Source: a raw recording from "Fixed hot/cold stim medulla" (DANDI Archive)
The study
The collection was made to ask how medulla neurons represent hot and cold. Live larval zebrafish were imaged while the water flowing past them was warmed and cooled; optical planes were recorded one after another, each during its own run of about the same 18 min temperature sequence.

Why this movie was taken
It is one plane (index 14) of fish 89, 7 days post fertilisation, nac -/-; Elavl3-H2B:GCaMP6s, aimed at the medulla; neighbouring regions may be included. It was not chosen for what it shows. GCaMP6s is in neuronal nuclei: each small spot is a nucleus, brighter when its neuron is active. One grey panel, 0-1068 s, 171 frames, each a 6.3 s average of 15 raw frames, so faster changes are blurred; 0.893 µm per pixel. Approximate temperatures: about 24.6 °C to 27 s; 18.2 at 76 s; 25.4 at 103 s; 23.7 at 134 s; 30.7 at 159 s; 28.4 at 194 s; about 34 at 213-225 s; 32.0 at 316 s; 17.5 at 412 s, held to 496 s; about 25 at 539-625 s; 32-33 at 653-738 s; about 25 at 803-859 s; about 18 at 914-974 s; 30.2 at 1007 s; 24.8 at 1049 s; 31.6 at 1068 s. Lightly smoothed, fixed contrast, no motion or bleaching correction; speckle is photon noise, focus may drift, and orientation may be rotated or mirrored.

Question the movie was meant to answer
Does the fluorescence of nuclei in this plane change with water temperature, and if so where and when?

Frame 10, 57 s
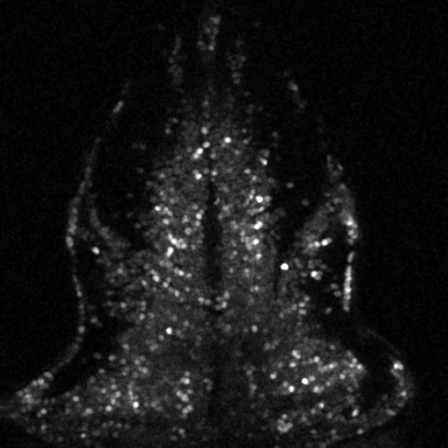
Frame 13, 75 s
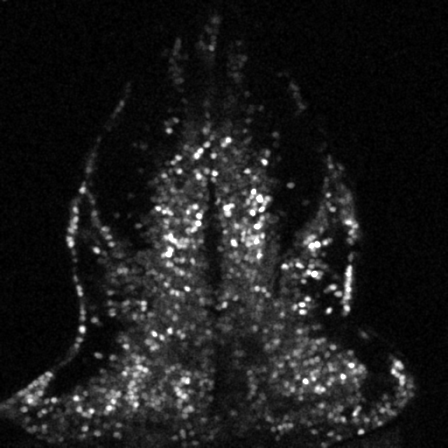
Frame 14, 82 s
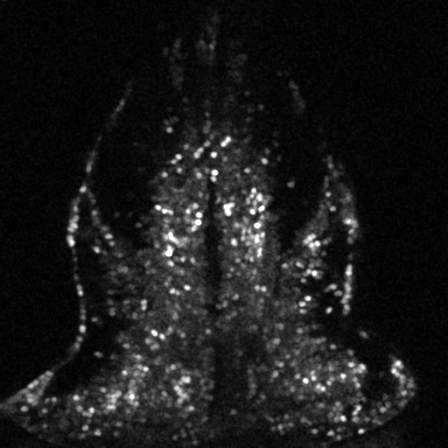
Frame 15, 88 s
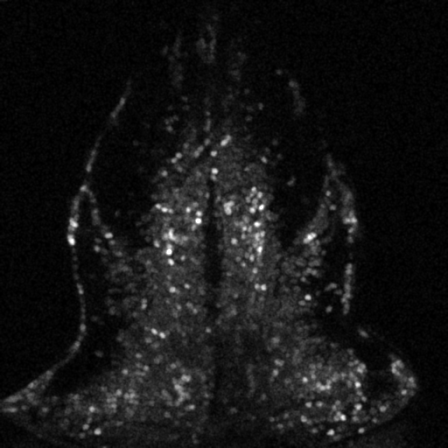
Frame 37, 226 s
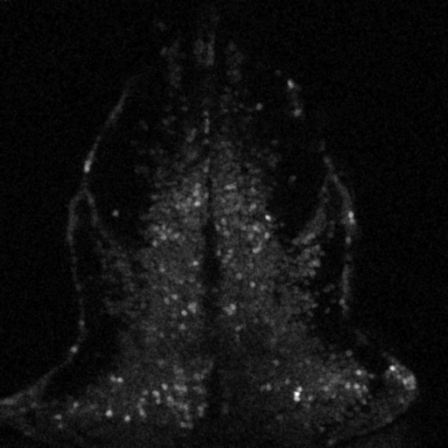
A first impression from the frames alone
Paired spinal-end columns surge at the end of the two later coolings but not the first, which reached about the same temperature. Seen: the columns stay faint at 75, 82 and 88 s although the water had reached about 18.2 °C and mid-medulla was strongly active. They surge at 396-408 s and again at 911-917 s (water about 18 °C), while the cells between them barely change. The first and third coolings start near 25 °C, end near 18 °C and last a similar time, so neither threshold temperature nor cooling rate clearly explains the missing first surge. Inference: the response may be history-dependent. Earlier heat or a previous cold episode could have sensitised or disinhibited a motor or arousal pathway. The first cooling may also have turned round just before the threshold or latency was reached.

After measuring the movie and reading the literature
Paired spinal-end columns skip the first cooling
In one young zebrafish, two columns of nerve cells at the spinal end of the hindbrain flared briefly on the second and third coolings but hardly on the first, although the water got nearly as cold; why is not settled.

What is seen. At the narrow end of the hindbrain two columns of nuclei flank the midline. In plane 14 they rise 4-5 fold near the bottom of the second and third coolings but only 0.4-0.8 fold at the bottom of the first. In the neighbouring plane 15, a separate run, the figures are 0.4-0.7 fold, then about 5 and 10 fold. In 14 of 15 and 9 of 11 column nuclei the first peak is under half of both later ones. The first reader's "stay faint" needs one correction: frame 13 holds a small real bump, about a tenth of the later surges.

The raw data were averaged 15 frames at a time, lightly smoothed and not motion corrected. That blurs onset times but would not remove a 12-25 s surge from the first cooling in two runs. The image moved under one pixel at the compared peaks and the columns were in focus.

Scope. This is one fish. Plane 12 catches only six caudal responders, plane 17 has no such columns, and the other two fish show no homologous columns and no weak first cooling. Nor are the columns unique: 19-28% of nuclei driven by both later coolings barely responded to the first.

What is untested. The decisive experiments, identical ramps with and without earlier heat and a tail record, do not exist here. I asked instead whether surges start at a cold-driven activity that the first cooling had already exceeded. Choosing reference nuclei only on the later coolings, which works against the idea, one of four surges passes clearly: plane 15, third cooling, 119 of 150 reference nuclei were lower at surge onset than at the first-cooling peak, with nominal water near 19-20 °C rather than 18.0. Plane 14, third cooling, passes with one choice and not the other; the second coolings do not discriminate. A frame later, overall drive exceeds the first-cooling peak in all four, though that may include the surge itself. So a turn-round just short of ignition is a serious rival, and chance motor episodes remain (0 of 2 against 4 of 4, p=0.067).

History or state is my preferred reading at about 45%. Both later coolings follow 32 °C water; the first follows rest near 25 °C, and is always first in the recording. Sensitisation by earlier cold is less attractive, because the fish had presumably met the sequence in earlier planes.

The record contains no results and no source paper was found. The nearest print I opened is a hindbrain calcium surge on cooling to 11 °C, one exposure per larva (PMC8996001). Left as new are the paired caudal columns and their first-versus-later difference.

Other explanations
(1) The first ramp turned round just before ignition. For: bump at frame 13 in all four columns (2 sides x 2 planes), immediate rewarming, and 3 of 4 surges do not clearly start below the first-cooling drive. Against: plane 15 cooling 3. About 30%.

(2) Chance motor or struggle episodes, likelier in deep cold. For: brief, bilateral, double-peaked once. Against: similar timing in two runs; but 0 of 2 v 4 of 4 gives only p=0.067 (Fisher, my arithmetic). No tail record. About 15%.

(3) State at the start of a recording (laser just on, resting fish). Cannot be separated from thermal history, since the first cooling is always first; contained in the 45% above.

(4) Drift, focus, bleaching, averaging. Shift <1 px, columns in focus; bleaching would weaken later responses. <3%.

(5) Pathological calcium wave. Against: spatially selective, both sides together, decays while water stays at 17.5 °C. <5%.

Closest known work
Nearest: PMC8996001 (opened in passages). Larval zebrafish, nuclear GCaMP6s, gradual cooling to 11 °C evokes a calcium surge in pretectum and hindbrain, discussed as possible failed calcium efflux. Same: species, indicator type, cold-evoked hindbrain surge. Left as new: paired caudal columns, milder cold (about 18 °C), and first-versus-later difference; that study exposed each larva once.
PMC12151342 (opened in passages): swim initiation depends on temperature, its change and swim history over seconds; here minutes, and no behaviour.
PMC11105118 (review, opened in passages): zebrafish innocuous thermal sensory neurons do not adapt over tens of seconds; adapting features arise later.
PMC5025543 (opened in passages): 18 °C cold stressor enhances dark avoidance; no imaging of these cells.
PMC6134141 (not opened; search listing): hindbrain activity during locomotion, a lead for motor identity.

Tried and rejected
Drift, focus loss and saturation as causes: rejected. A simple cold-drive threshold: contradicted clearly in 1 of 4 surges, ambiguous or weak in 3; my earlier sets made this look stronger because they select on a response in cooling 1. General weakness of first coolings in other fish: not found in fish 85 or 94, where the second cooling has more non-responders. Motion marking a struggle: not testable on averaged frames. One script failed on a missing module.

